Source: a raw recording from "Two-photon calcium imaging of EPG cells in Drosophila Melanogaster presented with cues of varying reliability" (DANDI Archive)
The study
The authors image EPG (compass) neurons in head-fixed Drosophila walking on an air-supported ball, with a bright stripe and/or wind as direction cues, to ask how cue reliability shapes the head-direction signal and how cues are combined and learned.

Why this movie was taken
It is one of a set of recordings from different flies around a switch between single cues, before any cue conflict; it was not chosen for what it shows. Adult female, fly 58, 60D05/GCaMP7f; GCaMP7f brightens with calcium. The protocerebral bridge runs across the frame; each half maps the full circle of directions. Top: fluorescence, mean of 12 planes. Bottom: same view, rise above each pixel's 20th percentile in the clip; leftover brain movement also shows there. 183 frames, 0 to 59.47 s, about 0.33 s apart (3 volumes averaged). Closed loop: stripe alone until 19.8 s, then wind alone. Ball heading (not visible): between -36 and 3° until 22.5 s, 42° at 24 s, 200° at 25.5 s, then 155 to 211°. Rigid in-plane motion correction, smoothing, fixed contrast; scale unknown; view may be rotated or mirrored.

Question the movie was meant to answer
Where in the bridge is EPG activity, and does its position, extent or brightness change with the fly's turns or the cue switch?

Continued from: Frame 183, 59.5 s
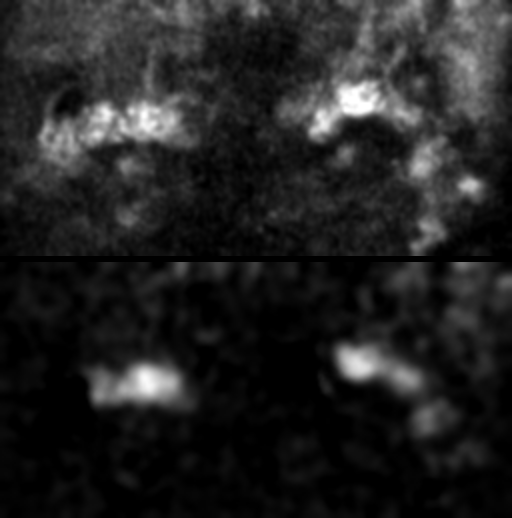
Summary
EPG neurons represent heading as one activity bump on the ellipsoid body ring, copied into each half of the bridge. In other work, recurrent excitation and inhibition shape the bump, turning signals move it and external cues anchor it. Here both copies usually shifted together, but the bump was loosely held. Under the stripe it drifted across several glomeruli by 4.9 s with little turning, fell near baseline by 7.2 s once the fly stopped turning, restarted broadly at 13.7 s as it turned again, and faded. A readable bump returned at about 18.3 s and survived the cue switch. During the large turn it moved to lateral glomeruli in one half and medial ones in the other (24.2 to 24.5 s), becoming strong and compact. Under wind it gave way to a rival site while heading was nearly steady (26.8 to 30.1 s), slid back by 39.9 s as the fly turned back, wobbled, then faded during a second standstill. After near silence at 49.0 s it restarted broadly, narrowed by 53.6 s, dipped at 56.5 s and recovered close to the same place by the end.

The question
EPG activity occupied most parts of both arches at different times, mainly alternating between lateral/medial (24.5, 43.5 s) and medial-to-mid/mid-to-lateral (30.1, 59.5 s) sites. Its position and brightness changed with the large turn: from 21.6 to 26.5 s the bump moved about 175° in both halves while heading rose about 210°, although it started slightly before the turn and arrived by 24.5 s. The slow return from 155 to 208° (31.5 to 40.5 s) was followed in the same direction, but by about 100°. Other shifts did not follow heading: those by 4.9 and 19.3 s, and the 170° handover by 30.1 s for a turn of about 15°. The cue switch at 19.8 s caused no visible immediate relocation. Calcium strengthened through 21.6 s, but comparable rises occurred without a switch. Brightness followed movement more clearly than cue: the bump faded to silence when heading stopped changing, under each cue. One switch in one fly leaves cue effects unresolved.

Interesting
1. EPG activity nearly vanished during each standstill (heading constant from 4.5 to 12.0 s and 42.0 to 49.5 s), within about 3 to 5 s of stopping, and restarted as turning resumed (13.7, 51.0 s). I am fairly confident of this link. Another fly in the set also faded to baseline in a long standstill, though a third kept a dimmer bump. The broadness of the restarts is less certain: that other fly restarted with a compact bump. Excitation may recover before inhibition here. Aligning calcium to forward ball speed, and imaging the inhibitory Δ7 neurons, would test it.

2. The bump moved in two ways: replacement by a distant rival without a matching turn (26.8 to 30.1 s), and gradual recruitment of neighbours that paused and resumed with the fly's turning (33 to 39.9 s). The slide brought the bump to within about one glomerulus of its earlier place at the same heading, as a correcting pull from wind or over-strong turning input would. Confidence is moderate, because tissue moved and GCaMP7f blurs fast sweeps. Faster imaging with detailed heading, repeated in darkness, would separate them.

3. After the incomplete dip at 56.5 s the bump recovered close to its place, whereas near silence was followed by broad restarts that missed the last site and were both centred mid-arch despite very different headings. Residual firing may preserve heading, and without it the ring may restart at a site of its own. With so few events, this is tentative; brief graded optogenetic silencing of EPG neurons would test whether memory fails below a threshold.

